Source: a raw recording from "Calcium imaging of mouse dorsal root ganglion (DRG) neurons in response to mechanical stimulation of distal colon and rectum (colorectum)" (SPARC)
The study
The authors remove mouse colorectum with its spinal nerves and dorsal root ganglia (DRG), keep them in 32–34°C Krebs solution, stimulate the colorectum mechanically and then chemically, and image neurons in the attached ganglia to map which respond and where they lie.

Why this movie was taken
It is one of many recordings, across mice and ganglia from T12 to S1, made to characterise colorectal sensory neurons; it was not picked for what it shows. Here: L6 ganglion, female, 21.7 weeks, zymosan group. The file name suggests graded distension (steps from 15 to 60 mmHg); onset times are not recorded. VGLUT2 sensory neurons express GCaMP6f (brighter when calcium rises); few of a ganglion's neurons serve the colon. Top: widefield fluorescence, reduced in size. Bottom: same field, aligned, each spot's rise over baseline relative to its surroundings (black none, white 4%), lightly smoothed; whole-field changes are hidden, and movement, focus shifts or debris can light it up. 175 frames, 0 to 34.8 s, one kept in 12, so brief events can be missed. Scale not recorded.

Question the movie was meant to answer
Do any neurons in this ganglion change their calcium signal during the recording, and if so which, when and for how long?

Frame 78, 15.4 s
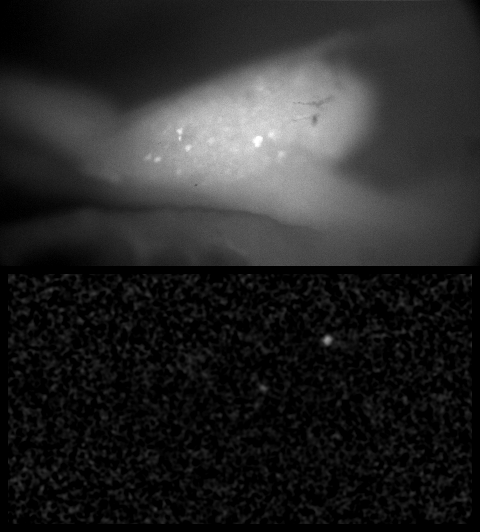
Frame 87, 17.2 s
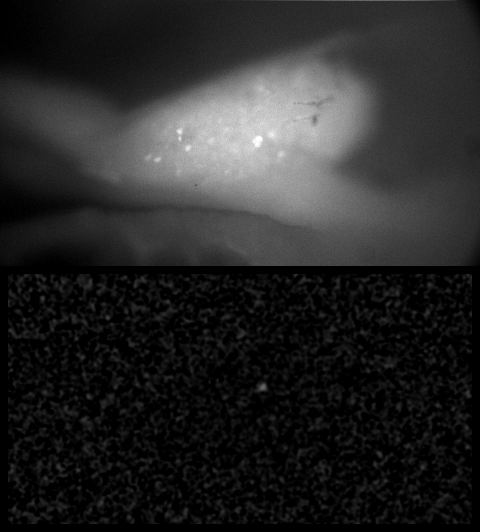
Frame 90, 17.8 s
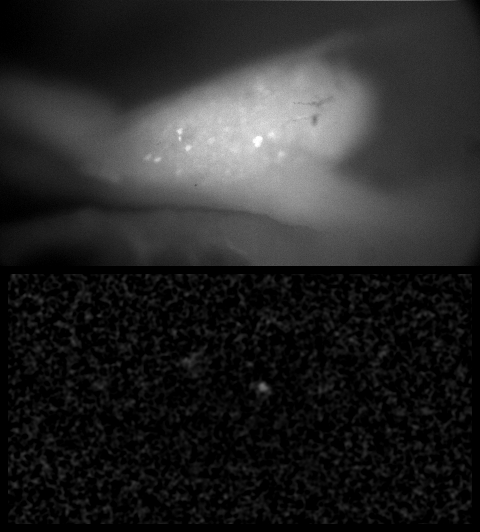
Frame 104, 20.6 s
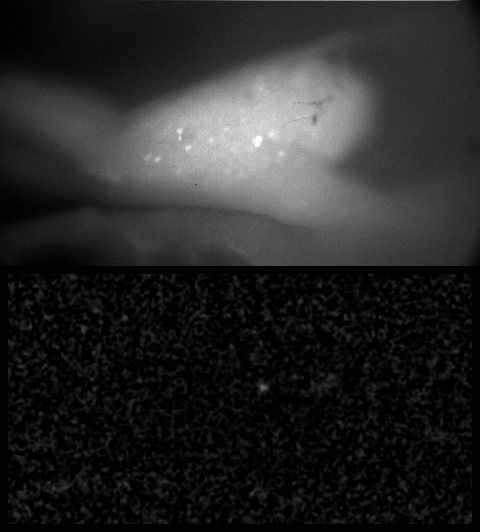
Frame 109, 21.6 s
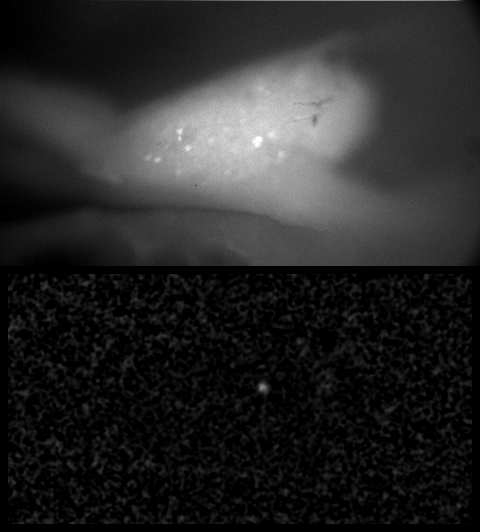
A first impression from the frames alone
The second neuron is quiet or weak while the ganglion is displaced and bursts as it springs back. Seen: the soma is raised from about 2.2 s, sags within half a second of the 15.0 s displacement, and is near noise by 17.2 s. It gives only a weak two-humped rise near 23.0-23.8 s during the larger displacement, then climbs strongly at 26.2-26.6 s as the ganglion returns. It fires again at 31.2-32.4 s with no shift. Inference: if displacement marks the higher pressure steps, this cell may prefer low pressure, be silenced by strong stretch (adaptation, conduction or depolarisation block, or an unloaded ending), and give an off-response. A non-monotonic afferent would be unusual among stretch-sensitive colorectal fibres, which mostly fire more at higher pressure. A rival reading is that displacement moves this edge soma out of focus and hides its signal; its outline looks elongated at 15.8 s. Silence during the partial return at 19.9-21.3 s and the late burst at 31.2 s argue against focus alone.

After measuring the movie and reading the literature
Irregularly bursting sensory neuron, probably not pressure-release cell
A sensory nerve cell seemed to go quiet when the bowel was stretched hard and to fire on release; it does so once, but the same spot in two repeat recordings at other depths shows no such pattern and fires at other times, so irregular firing is the simpler reading.

What is missing comes first: there is no pressure trace, and no second distension recording at this cell's own focal plane. The verdict therefore rests on repeats at other depths.

The neuron is real and its time course is as the first reader described. It is nearly continuously active from 2.0 to about 16 s, near baseline from about 17.2 to 19.4 s, weakly active at 22.8-24.2 s, and bursts at 26.0-27.4 and 31.2-32.6 s, at 3-6% against noise below 0.5%. It had already dipped at 12.6 s, before any clear displacement, and rebounded to 5.6% at 16.0 s while displaced. Silence is therefore not a clean consequence of displacement.

Focus is not the answer. The ganglion moves less than one pixel of this reduced movie, nearby sharpness shows no step, and the soma's signal keeps its place and width. The signal is in the fluorescence panel itself, so panel processing did not create it.

Could this be pressure tuning? Displacements in three distension movies share a period near 6.45 s, which gives four inferred steps; other cells switch on at the first. In the main movie the cell's mean falls over the steps (5.4, 5.1, 2.1, 1.2%) and it rises at three of four step ends; offset locking gives p = 0.036, uncorrected. But pressure is confounded with order, and neighbours that fire at step 1 also decline.

The repeats go against tuning. At the other planes the pattern appears in 0 of 2 distension movies and 0 of 8 step ends. One is near baseline in all steps; the other fires before the first step and inside a high step. Across five movies, 4 of 11 bursts fall outside any inferred stimulus, two of them at the cell's own plane. Against my reading: three of four shear bursts come after the flow-related movement and may be evoked, the first burst in the main movie coincides with step 1, and the spot is narrower at the other planes, so it may be a different cell.

The best reading is irregular bursting of one afferent (about 65%), with fatigue over successive steps the main rival (about 18%). Cause is untested: neither gut contraction nor zymosan can be judged here, and nothing shows that the cell serves the colorectum. Ongoing DRG activity is known from calcium imaging (PMC11017743). The group's texts read here describe four excitatory classes and I found no inhibited class. The nearest match to the first reader's idea is a passing mention of constitutively firing bladder afferents inhibited by noxious stimuli (PMC13254814). Recorded pressure, randomised steps and repeats at this focal plane would settle it.

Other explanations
1. Low-pressure-preferring cell silenced by strong stretch, with an off-response (first reader). For: step means fall; rises at three of four inferred ends in main, +1.8, +0.4 and +3.8%, but -0.6% at the first; p = 0.036, uncorrected. Against: 0 of 2 repeats (offset p = 0.59 and 0.28), 5.0% burst inside a high step in Lyr3, rebound at 16.0 s under displacement, burst at 31.2 s without a shift. About 12%.
2. Low-threshold response that fatigues over successive steps (order effect), with or without ongoing firing. For: the neighbour at (85,293) falls from step 1 to step 3 in 3 of 3 distension movies, and (110,225) falls 2.9 to 0.2% in main. Pressure and order are confounded (steps presumed ascending). Against: the cell stays at 5.5% and 6.0% in the gaps after steps 1 and 2, so it does not follow step edges. About 18%.
3. Focus or displacement artefact. Against: shift under 0.8 px, stable sharpness, constant soma place and width, no correlation of signal with shift after 15 s (r = 0.03). For: over the whole movie r = 0.54, which the shared early/late order can give. About 3%.
4. Bursts driven by spontaneous gut contraction: a mechanism within the best explanation, not tested. The Krebs recipe lists no muscle blocker.

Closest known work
Nearest: PMC13254814 (opened, passages), bladder single-fibre preprint; mentions an occasionally seen fourth class with constitutive firing that is inhibited by noxious stimuli, not studied further. Same: activity with silence at high pressure. Differs: bladder, spikes with measured pressure. What is left as new: at most one unrepeated colorectal-preparation cell.
PMC11017743 (opened, passages): spontaneous calcium activity in L4 DRG neurons in inflammatory pain models. Same: ongoing activity seen by GCaMP. Differs: in vivo, paw or joint.
PMC6513768 (opened, passages): L6 GCaMP6f recording of 791 colorectal afferents with the same steps; four classes. In the passages read, no inhibited or off class.
PMC7991386 (opened): method paper of the same group; no such pattern found in its text.
PMC6288476 (opened, passages): review of colorectal afferents; does not show this.
PMC3791392 (opened, passages): stretch-activated colon endings; not close.

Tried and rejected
- Registration, sharpness and Gaussian fits to test loss of focus: rejected.
- Could processing have made it? The signal is measured in the top panel, not only in the lit-up bottom panel, so display scaling or baseline choice there is not the source. Keeping 1 frame in 12 samples every 0.2 s against transients of about 1.3 s (paper): bursts of a second or more are safe, single spikes within them are not resolved. The top panel is reduced in size, so overlapping cells may be mixed.
- Onset and offset locking by circular shift, all three distension movies: main on 0.20, off 0.036; Lyr2 on 0.85, off 0.59; Lyr3 on 0.86, off 0.28. Only one of six is below 0.05, before correction.
- Positive control for pressure coding: cell (89,352) in Lyr3 gives 0.2, 0.2, 3.6, 10.7% over the steps. Cross-plane control: (121,263) rises at later steps in both main and Lyr3.
- S1 movie: drift streaks, no clear step structure; not used.
- First script failed on a library option and was rerun.

